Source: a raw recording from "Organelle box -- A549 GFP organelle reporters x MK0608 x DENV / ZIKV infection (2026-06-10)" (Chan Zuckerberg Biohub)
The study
Live A549 human lung adenocarcinoma cells carrying one GFP organelle marker and one mCherry virus reporter were filmed with MK-0608, an inhibitor of viral genome replication, or DMSO vehicle, with or without the virus matching the reporter. With this marker the arms are uninfected or Zika virus, each with DMSO or drug.

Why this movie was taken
It is one of nine fields of the uninfected, 30 uM MK-0608 arm, a no-virus control for the drug; fields of one well may overlap and are not independent replicates. Top left: GFP-SEC61B (endoplasmic reticulum), maximum projection that may not span the cells' whole depth. Top right: label-free phase, one plane. Bottom left: mCherry pAL17, a ZIKV translocation sensor; from general knowledge, such sensors are ER-anchored and enter the nucleus once cut by viral protease. Bottom right: merge, GFP green, mCherry magenta. Spinning-disk confocal, 0.352 µm per pixel, only 4 frames at 0, 6, 12 and 18 h after the first; cells may move, divide or detach unseen between frames. Gamma 0.7, fixed contrast, bright parts may saturate; no bleaching, drift or focus correction.

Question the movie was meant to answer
Without virus but with the drug, what do the ER marker, the sensor's distribution and the cells look like over 18 h, for comparison with the other arms?

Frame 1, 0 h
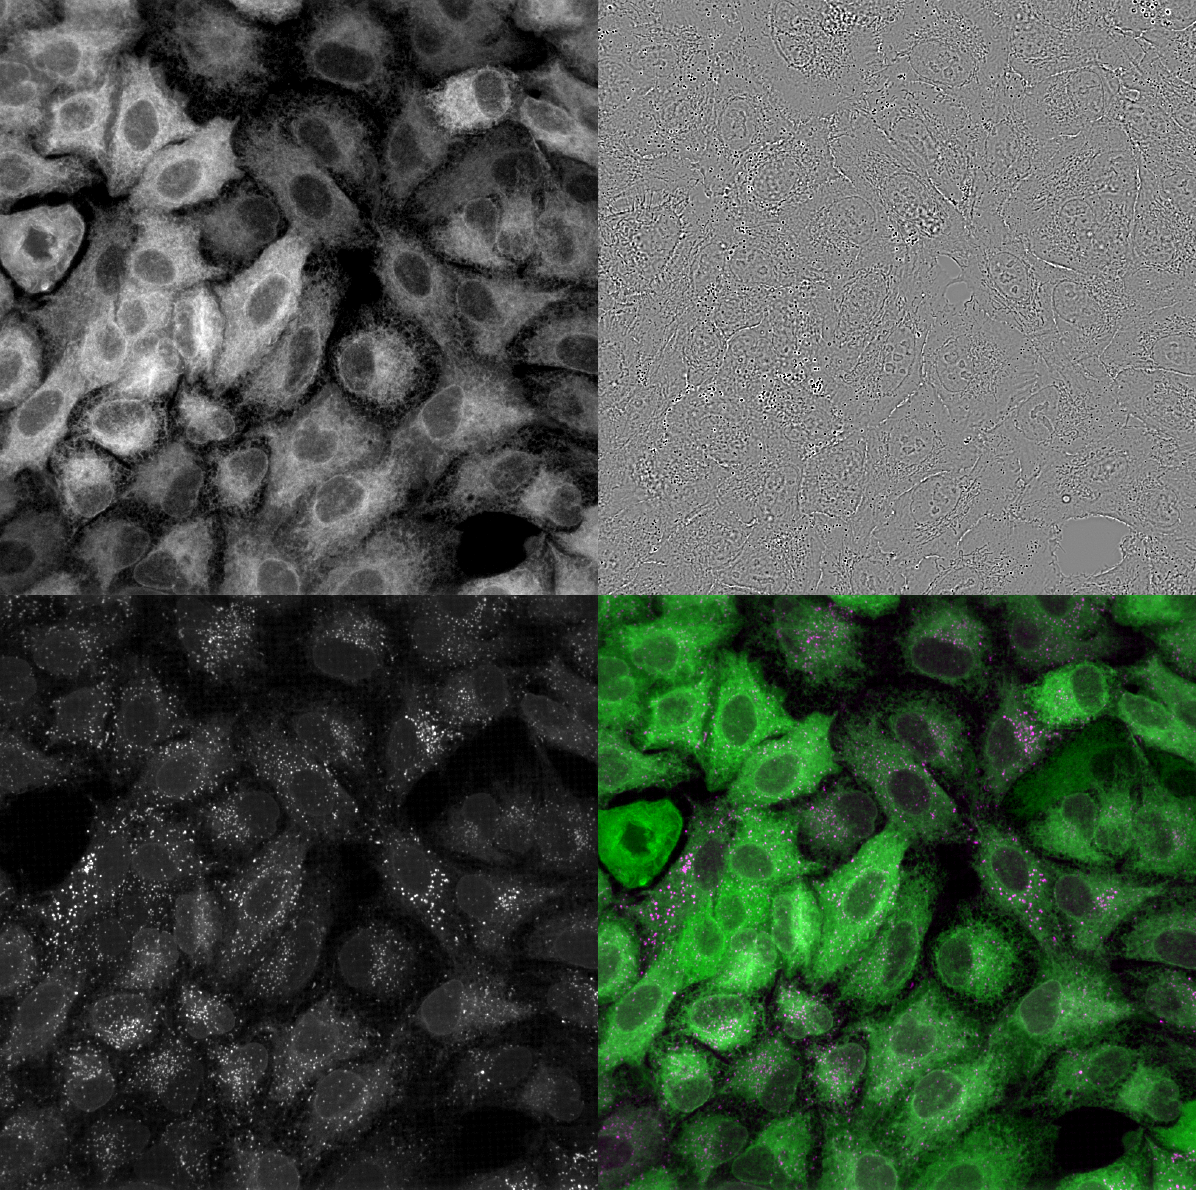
These are A549 lung epithelial cells, whose endoplasmic reticulum (ER) folds membrane and secreted proteins and is the membrane Zika virus remodels to replicate. GFP-SEC61B, a subunit of the protein-import channel, labels that membrane. The mCherry sensor should stay outside the nucleus until viral protease cuts it. MK-0608 is a nucleoside analogue that blocks the viral RNA polymerase; with no virus here, any change would reflect the drug, culture or imaging, and only the DMSO arm can separate these.

At the start the ER looks intact: it outlines nuclear envelopes, is dense around nuclei and thins into a lacy network at cell edges. In several compact cells dense ER already sits to one side of an off-centre nucleus. SEC61B level varies widely between neighbours, probably because of unequal transgene expression. The cells form a nearly confluent, spread layer with a few gaps. One compact, ER-bright cell at the left edge has drawn back from its neighbours and has an irregular ER-free centre, possibly mitotic chromosomes, though it is not strongly rounded in phase and a single frame cannot settle this.

The sensor lies mostly in cytoplasmic puncta, often clustered beside nuclei, perhaps lysosomes where mCherry resists degradation. Nuclei also carry a faint, even signal without any virus, about 0.9 times that of the surrounding cytoplasm, whereas SEC61B over the same nuclei is about 0.6. Overlying ER alone therefore seems too little; some free mCherry probably contributes. This is the baseline for scoring translocation. A few cells, including the compact ER-bright one, show almost no sensor.

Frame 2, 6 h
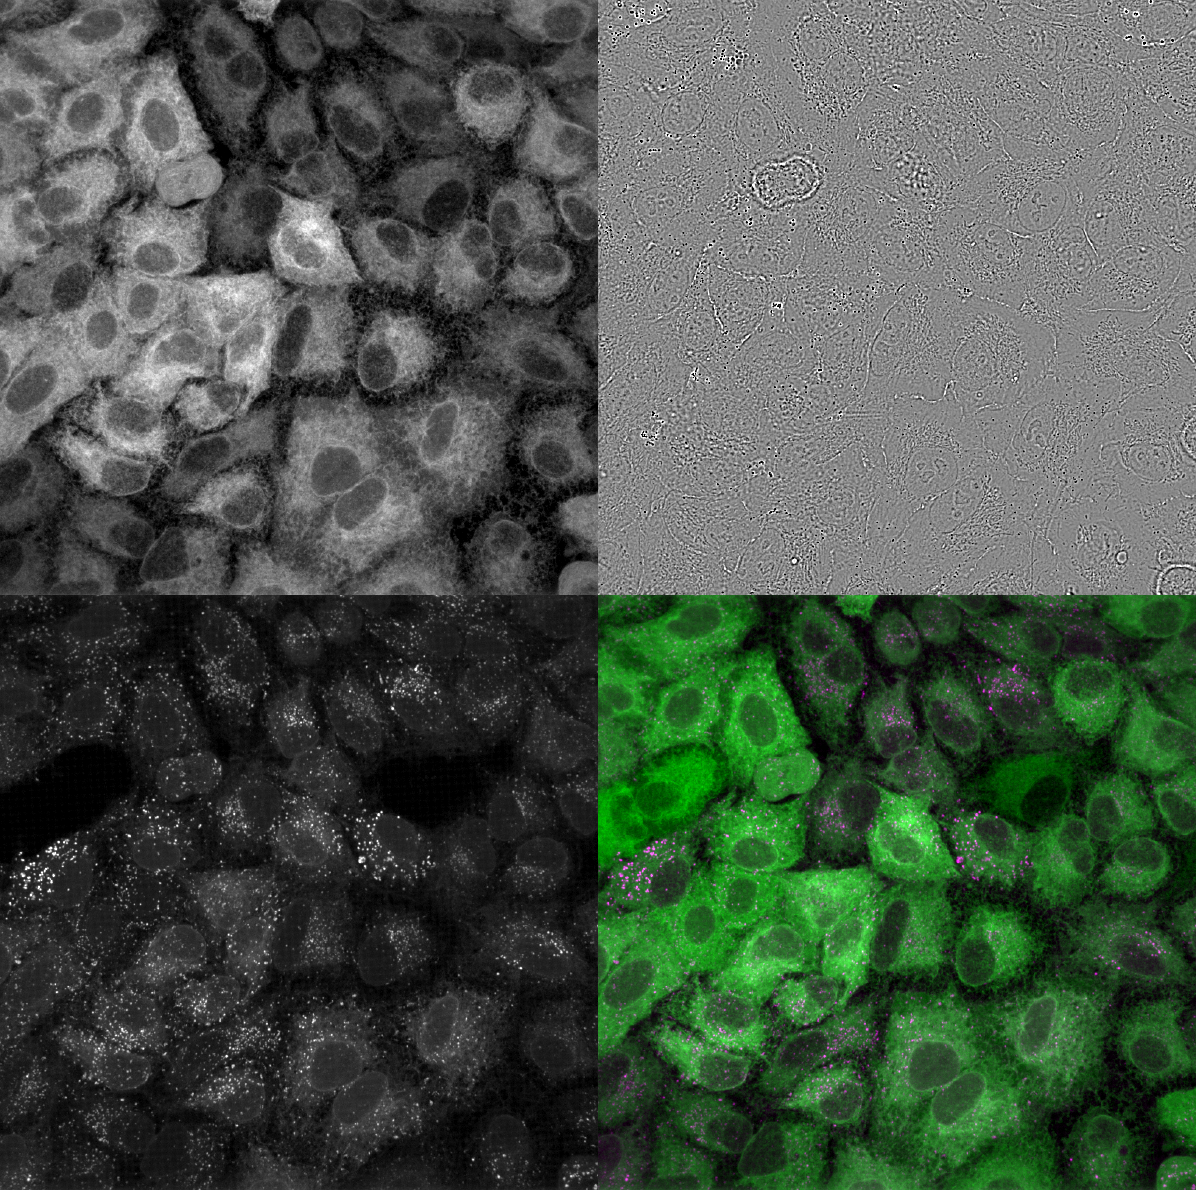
The cells are still moving, spreading and probably dividing, with no obvious drug injury to the ER in this field. Neighbours have rearranged, and cells have spread into the empty gap near the lower right. Below centre, two large cells have moved together, so that nuclei about 23 µm apart at 0 h are now about 15 µm apart, side by side. Each keeps its own sensor-bearing cytoplasm with a sensor-poor border between them, so they are more likely two touching cells than one binucleate cell.

The compact, sensor-poor cell at the left edge is gone, and a flatter sensor-poor patch there holds two nuclei, one oval and one lobed. This favours the earlier mitosis reading, although division and respreading went unseen. A two-lobed, phase-bright rounded cell at upper left, where a spread ER-bright cell had been, may now be dividing; its waist suits cytokinesis, but rounding before detachment is also possible. A second phase-bright rounded cell is cut by the lower-right corner.

SEC61B still outlines nuclear envelopes and a lacy peripheral ER, without the compact, intense perinuclear masses expected of flavivirus remodelling. The sensor stays mostly punctate, and its faint nuclear signal is unchanged, still about 0.9 times the surrounding cytoplasm, as expected without viral protease. Puncta-rich cells persist, so the puncta are part of the uninfected baseline.

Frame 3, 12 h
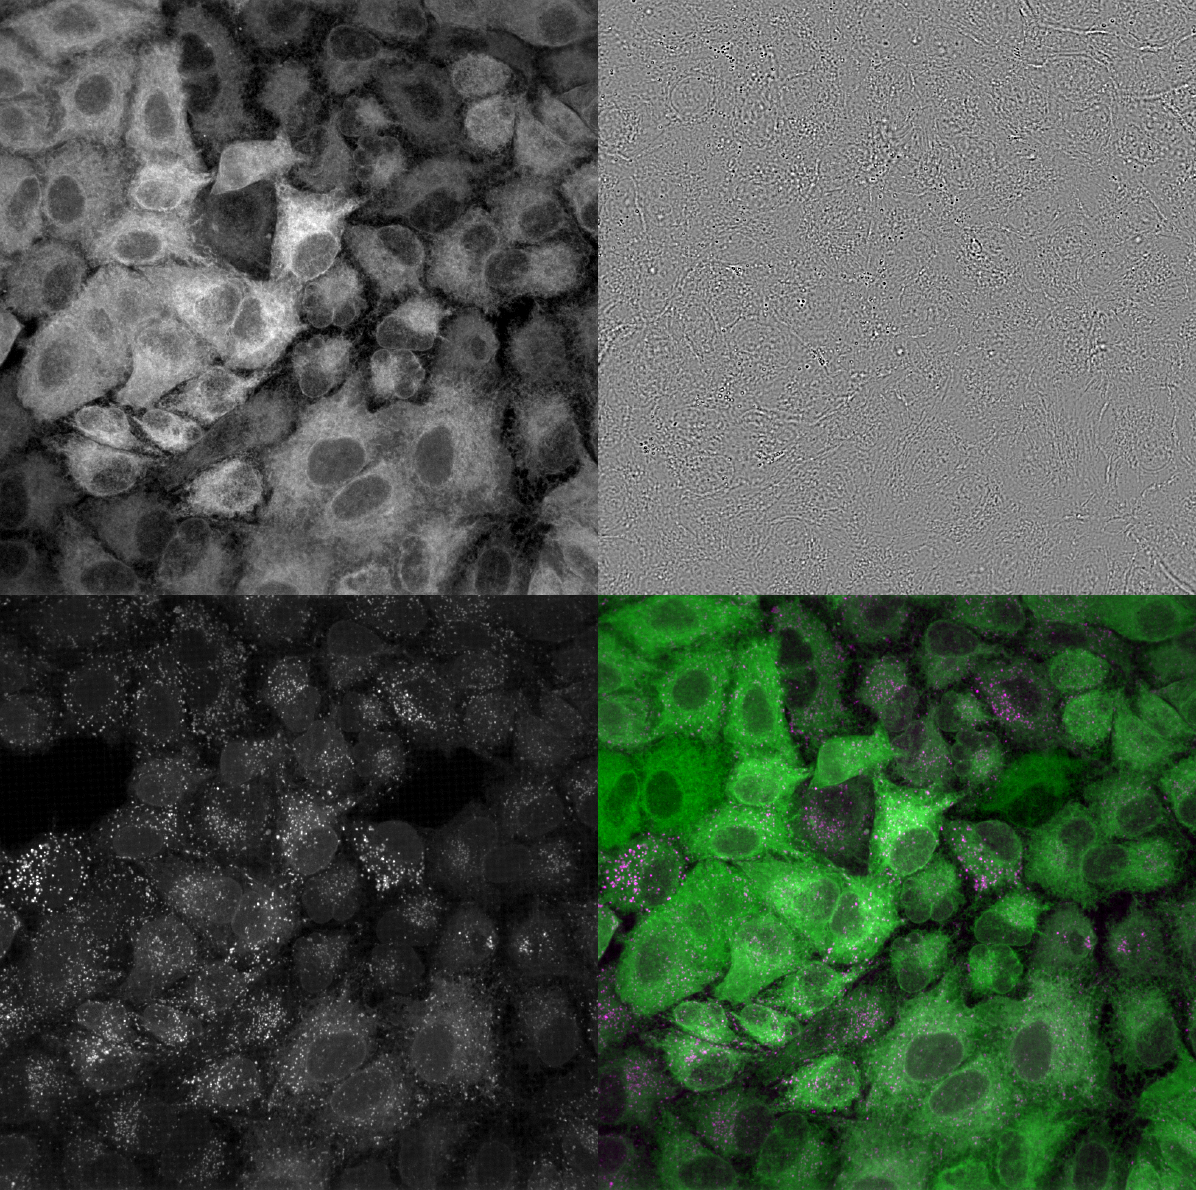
Several cells have probably completed division, so drug-treated A549 cells still appear to be cycling. The two-lobed rounded cell is gone, and two separate ER-bright cells flank its former site, favouring mitosis over detachment. At upper right, two small cells sit where one ER-bright cell was. Just right of and below centre, about four small cells occupy the area of two earlier single-nucleus cells, and at lower left one of two neighbouring ER-bright cells has given way to two small ones. These are probably daughters, though cytokinesis went unseen and migration could contribute.

At least three of the small central cells have lobed nuclei, each lobe outlined by SEC61B, and so do the small lower-left cells; the cells they replace had mostly smooth, single nuclei at 6 h. Nuclear envelopes may have re-formed around poorly gathered or missegregated chromosomes, or a nucleus in a newly compact cell may be indented by its surroundings. Uninfected DMSO cells in another well also show many lobed nuclei, so the drug is not needed to produce them, though it could still change how often they arise.

The ER remains lacy at cell edges, without intense flavivirus-like perinuclear masses. The sensor stays punctate, with no nuclear accumulation. The two touching large cells still have a thin sensor-poor seam between their cytoplasms, so they remain two cells rather than one binucleate cell.

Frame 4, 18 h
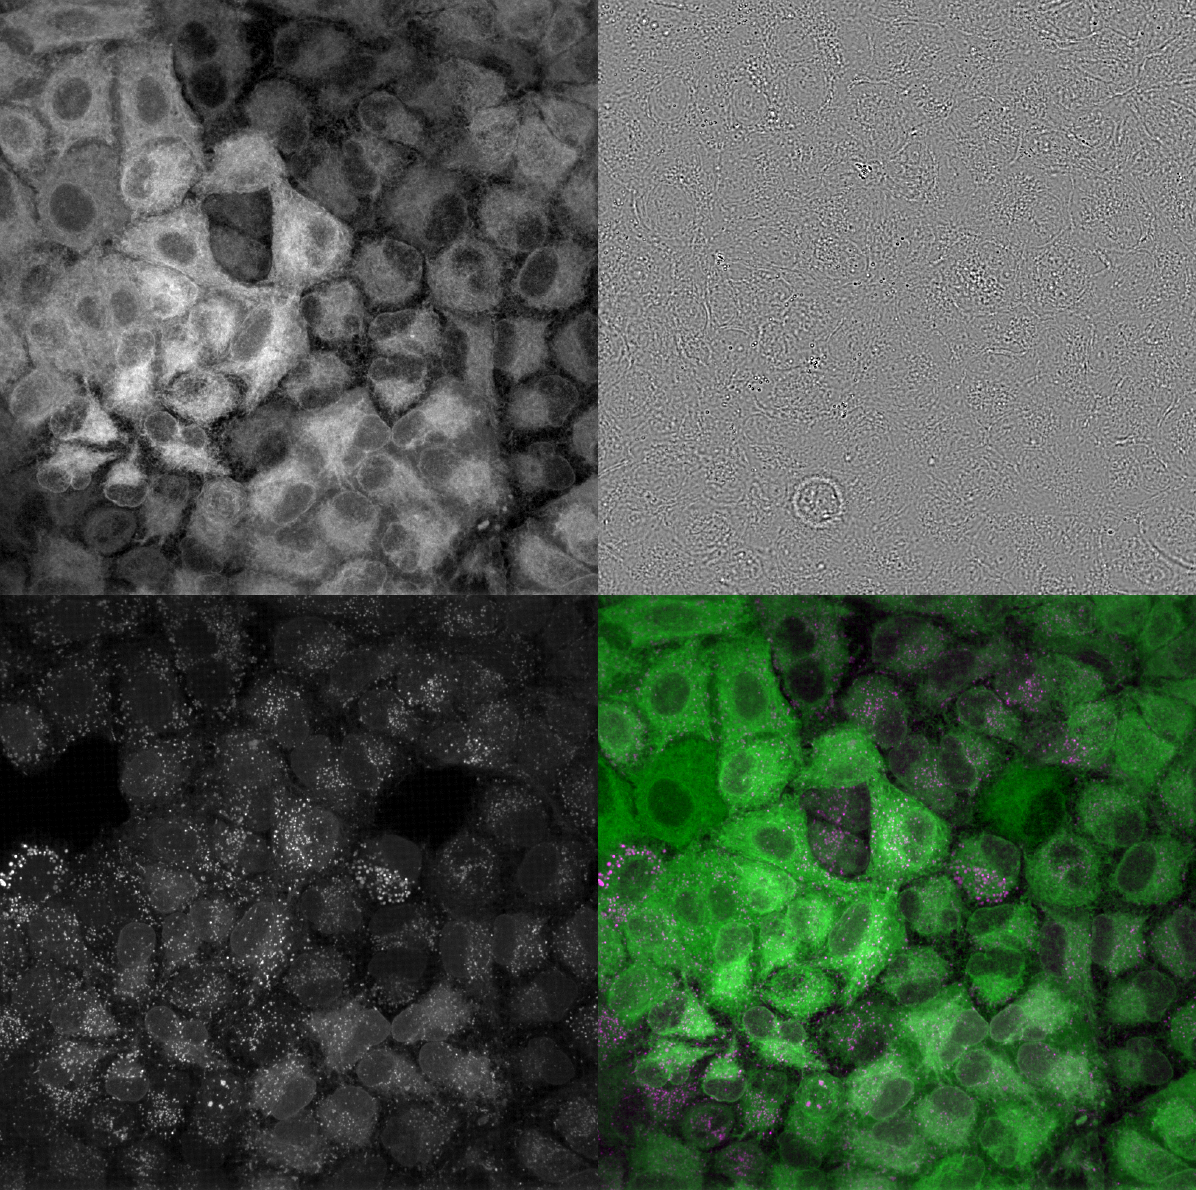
Drug-treated A549 cells are probably still dividing and the layer is becoming more crowded, so 30 µM MK-0608 has not visibly stopped the cycle. Where three large, single-nucleus cells lay below centre, about six to eight smaller cells now lie. Six of them share the strong diffuse sensor signal that marked the three large cells against most neighbours, as expected if each divided once; the rest may have migrated in. The lower-left ER-bright group now has four small cells, probably after a second division there. The SEC61B-dim central cell is now two dim neighbours sharing a border, the clearest probable daughter pair. Toward the bottom, one cell has newly rounded, phase-bright with concentric ER but no clear chromosome space, so mitotic entry and early death both remain possible.

Several small cells, notably at lower left, have lobed or paired nuclei. Uninfected DMSO cells show the same shapes, so they need no drug.

Many small cells pack ER beside off-centre nuclei, as some already did at 0 h and as uninfected DMSO cells do. This is milder than the intense, compact ER masses in Zika-infected DMSO cells. The sensor remains punctate. Its faint nuclear signal is still about 0.9 times the surrounding cytoplasm, as in uninfected DMSO, against about sixfold in infected DMSO nuclei by 18 h, so this background should not hide clear translocation.

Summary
These A549 cells keep an ER network continuous with the nuclear envelope, marked by SEC61B, while the sensor should stay outside the nucleus without viral protease. At 0 h the layer is nearly confluent, with lacy peripheral ER and mostly punctate sensor. By 6 h cells have rearranged and spread into a gap. The compact, sensor-poor cell at the left edge has given way to a flat patch with two nuclei, and a two-lobed rounded cell has appeared at upper left. By 12 h that cell is replaced by two separate cells, and small cells, several with lobed nuclei, have appeared near the centre and at lower left. By 18 h three large cells below centre have given way to about six to eight smaller ones, six of them sharing the large cells' strong diffuse sensor, and the SEC61B-dim central cell to two dim neighbours. Division best explains these changes, though its completion was never caught and migration contributes. ER packs beside nuclei in some cells from 0 h and in more small cells later, while the sensor remains mostly punctate.

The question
Largely answered for this field. SEC61B outlines nuclear envelopes and a cytoplasmic network in all four frames. The sensor stays mainly in cytoplasmic puncta; its faint nuclear signal holds at about 0.9 times the surrounding cytoplasm from 0 to 18 h. Uninfected DMSO cells look alike (about 0.9), whereas Zika-infected DMSO nuclei reach about sixfold by 18 h and gain intense, compact ER masses. In a related dengue reporter, uninfected cells likewise showed no rise in nuclear signal or perinuclear ER (PMC9640912). Cells remain largely attached, crowd and probably divide; 6 to 18 h show this best. Faint nuclear sensor and mild juxtanuclear ER are therefore baseline features, distinguishable from full infection but possibly not from weak or early infection. The movie cannot show that the drug has no effect: the comparison rests on few fields, those of one well are not independent, and four frames miss slow proliferation changes or brief events.

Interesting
1. Lobed or multiple nuclei appear in small cells at 12 and 18 h, where cells with mostly smooth nuclei probably divided. Uninfected DMSO cells have them too, one field already at 0 h, so the drug is not required; whether it changes their frequency is unknown. Chromosome missegregation, baseline instability, light stress or indentation in compact cells could each contribute. Test: image a DNA marker every few minutes with drug, DMSO and unilluminated controls, then count micronuclei.

2. Sensor-poor patches at the left and right persist to 18 h, and the left one held two nuclei after probable mitosis. Sensor loss or silencing may be inherited; such cells could not report infection. Persistence is fairly certain, the mechanism is a guess. Test: sort sensor-negative cells, measure transgene copy number and mRNA, and track their descendants.

3. Two puncta-rich cells, at the left edge and right of centre, seem to keep their heavy load through 18 h, with puncta gathered near the nucleus. Lysosomal retention is plausible, since mCherry stays fluorescent in lysosomes (PMC3931630), but identity across gaps is only probable. Test: co-label LAMP1, block lysosomal proteolysis, and compare sensor-free mCherry.

